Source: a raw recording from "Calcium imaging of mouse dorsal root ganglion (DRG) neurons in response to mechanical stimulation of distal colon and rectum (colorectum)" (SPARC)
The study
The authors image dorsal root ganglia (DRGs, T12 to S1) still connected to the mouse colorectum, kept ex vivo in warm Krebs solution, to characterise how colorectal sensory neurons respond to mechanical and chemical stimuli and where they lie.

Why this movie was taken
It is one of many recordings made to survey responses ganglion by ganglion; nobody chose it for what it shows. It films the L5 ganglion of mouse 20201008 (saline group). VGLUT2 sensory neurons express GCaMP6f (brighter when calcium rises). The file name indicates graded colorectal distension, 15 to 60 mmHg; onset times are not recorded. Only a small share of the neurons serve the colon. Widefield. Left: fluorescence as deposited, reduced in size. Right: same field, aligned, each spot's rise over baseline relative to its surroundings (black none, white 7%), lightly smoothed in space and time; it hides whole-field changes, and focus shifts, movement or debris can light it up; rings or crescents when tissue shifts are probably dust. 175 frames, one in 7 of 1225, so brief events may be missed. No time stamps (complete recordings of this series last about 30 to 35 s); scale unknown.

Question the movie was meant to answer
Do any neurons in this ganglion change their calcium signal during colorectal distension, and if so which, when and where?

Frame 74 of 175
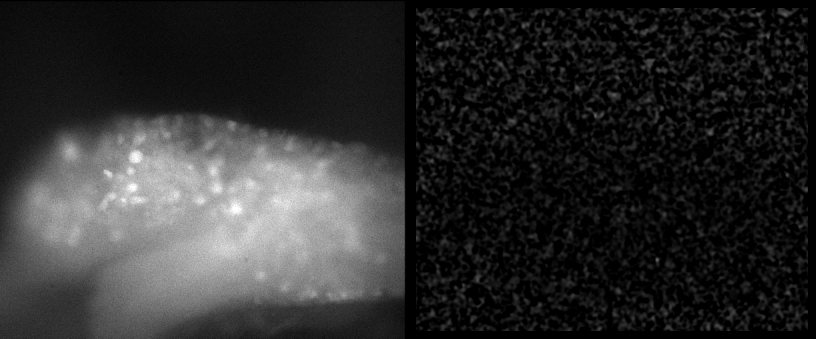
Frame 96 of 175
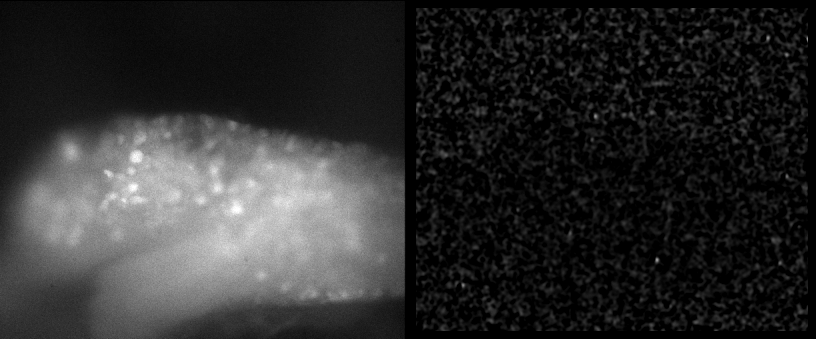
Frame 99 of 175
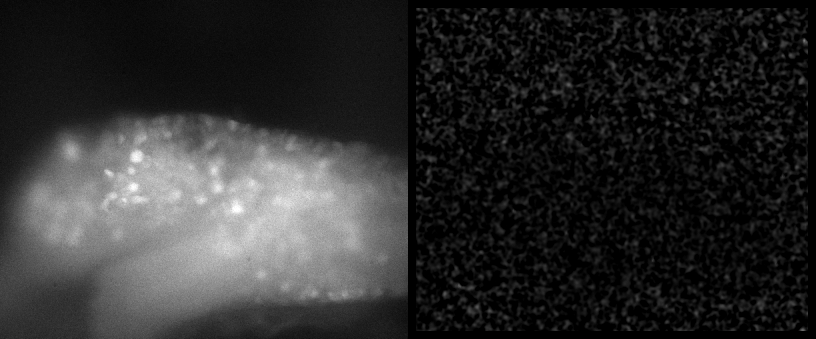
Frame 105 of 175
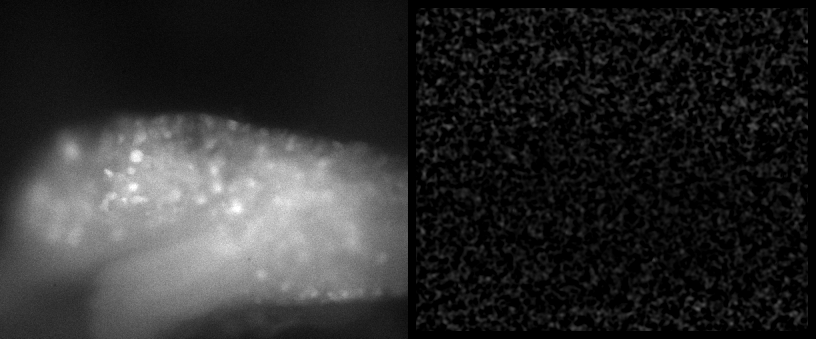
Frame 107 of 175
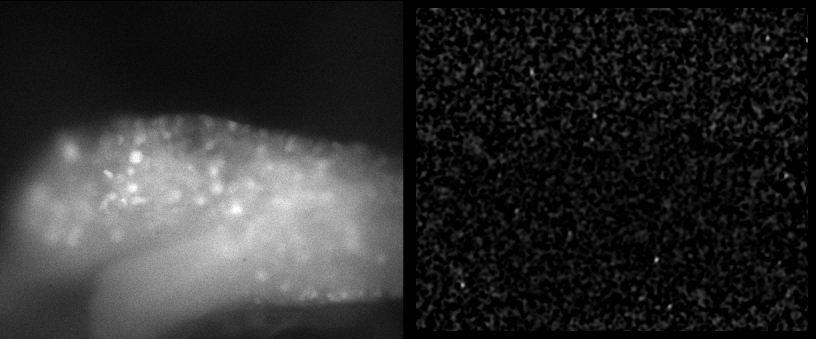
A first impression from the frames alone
Single deep neuron fires one brief calcium transient during the third pull. Seen: a compact patch appears in one sampled step at frame 84 (still clear at 85), at nearly 4% over its surroundings. It halves in about 0.4 s and is gone within about a second, while the displacement is still held. Nothing over the bath matches its size and time course. Known: fast rise with slower decay is how GCaMP6f reports a spike or short burst, and L5 holds very few colonic afferents. Inference: a rare high-threshold L5 afferent or a spontaneously active unrelated neuron. It did not answer the stronger fourth pull, which weakens the link to distension but could reflect fatigue, adaptation or unreliable invasion of the soma.

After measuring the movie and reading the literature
One sensory neuron flickers once, probably by chance
One spot the size of a nerve cell in a mouse spinal sensory ganglion gave one brief flash of calcium signal during the third of four gut stretches, and no repeat was seen in the other stretches filmed, so it is probably a real nerve-cell flash but nothing ties it to the stretch.

Few neurons of an L5 ganglion serve the colon: an earlier study with this preparation found 7 of 791 colorectal afferents there, all high-threshold. One L5 cell lighting up in a strong distension would matter if it followed the stimulus. What would decide that could not be run: the full-rate trace, repeated steps in the same plane, and a stimulus-free recording. So this is one event, in one spot, in one of four holds.

The event itself is there. At frame 84 a soma-sized patch brightens by about 3 % over its surround in one sampled step, then decays with a time constant of 2.8 sampled frames, about 0.6 s if the holds are the published 5-s steps. It is present in the raw panel with and without registration, so the difference panel did not create it. Keeping one frame in seven can hide the true peak and rise, but cannot invent six frames of decay. Its dark baseline spot, also seen at the mapped place in another layer, fits a dim neuron. That it is deep is untested.

The main measurement against it is a field jump of about 0.6 pixel at the same frame. Thirty other jumps change this spot by -1.49 to +1.39 %, against +2.62 % here, frames with the same displacement are flat, and a motion-and-focus fit predicts 0.4 of 3.1 %. Field-wide the step stands out only modestly (5.9 against 5.3 at the fourth release), but at this spot it is 2.68 against at most 1.38 %. An optical artefact is unlikely; a spike provoked by the movement remains possible.

The shape is close to the authors' single-spike transient (at least 3.5 %, 1.31 s), if slightly smaller and shorter. A spike or short burst is the natural reading, but inferred.

The link to distension is weak. Nothing comparable occurs in the other three holds, though a synthetic copy would have been detected in 106/110, 101/110 and 95/115 trials. Two repeats show none at the mapped place, with focus differing. Holds fill 55 % of the movie. One other L5 soma, in Lyr1, was bright before the first step, fired early in step 2 and ignored steps 3 and 4. That shows activity not graded with pressure, though its step 2 burst follows an onset closely. In vivo, about 10 % of control L4 neurons are spontaneously active.

Conclusion: probably a genuine one-off transient in one L5 neuron, most likely spontaneous or incidental. It is an ordinary new instance of a known signal (PMC7991386).

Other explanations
1. High-threshold L5 colorectal afferent firing once at the presumed 45 mmHg, about 15 %. For: 7 of 7 L5 afferents in PMC6513768 were high-threshold. Against: 1 event in 4 holds, about 2.3 s late, absent at the fourth hold (copy detectable in 95/115 trials) and in 2 repeats; PMC7991386 reports generally over 2 Hz trains to distension.

2. Motion, focus or dust, about 10 %. For: a 0.6 px jump at the same frame, lasting about as long as the transient. Against: 0 of 30 other jumps reaches it (largest rise 1.39 %), matched frames flat, signal decays while displacement stays.

3. Spike provoked by that same movement (gut contraction, nerve tug): inside the 75 %, not separable. Against: 31 such jumps in 174 transitions, so chance coincidence is about 18 %, and the other 30 evoke nothing.

4. Noise, about 1-2 %: 2.68 % against event-free sd 0.41 and maximum 1.38 at the spot, though the spot was picked from the whole field, where the margin is 5.9 against 5.3.

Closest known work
Nearest: PMC7991386 (opened): same system and indicator, single-spike transients of similar size and duration. Differs: evoked by root stimulation; distension responses are mostly trains. 
PMC6513768 (opened): same preparation, transients matched to intracellular spikes; 7 of 791 colorectal afferents in L5, all high-threshold. Differs: this spot does not respond at the fourth hold. 
PMC11017743 (opened, passages): spontaneous GCaMP6s activity in L4 DRG in vivo, 10.2 % of control neurons. Differs: in vivo, other ganglion and indicator. 
PMC6709205 and PMC9475039: not opened, seen only in search results. 
Left as new: only this single instance.

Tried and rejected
Tests that could not be run: full-rate trace (only 1 frame in 7 is available); repeated 45/60 mmHg steps in the same plane; a stimulus-free recording of this ganglion; depth. 
Motion/focus regression, 30 other jumps and 7 position-matched frames did not explain the event. No second site rises at that step. Mapping into Lyr1 (match 0.84-0.90) and Lyr3 (0.70-0.72 in two windows; a third, 0.41, disagreed) gave no matching transient; weak nearby excursions at Lyr1 frames 37, 160 and 164 (1.4-2.3 %, scores up to 5.3) were not accepted as events, and could not be ruled out as a cell. The Lyr1 active cell gave no clear transient in the main movie (largest excursions at frames 99-104 and 132, near movements). Field-wide sensitivity is limited: 33 of 60 synthetic transients recovered, so 'only one' means one detected. At this spot 650 of 720 copies were recovered.

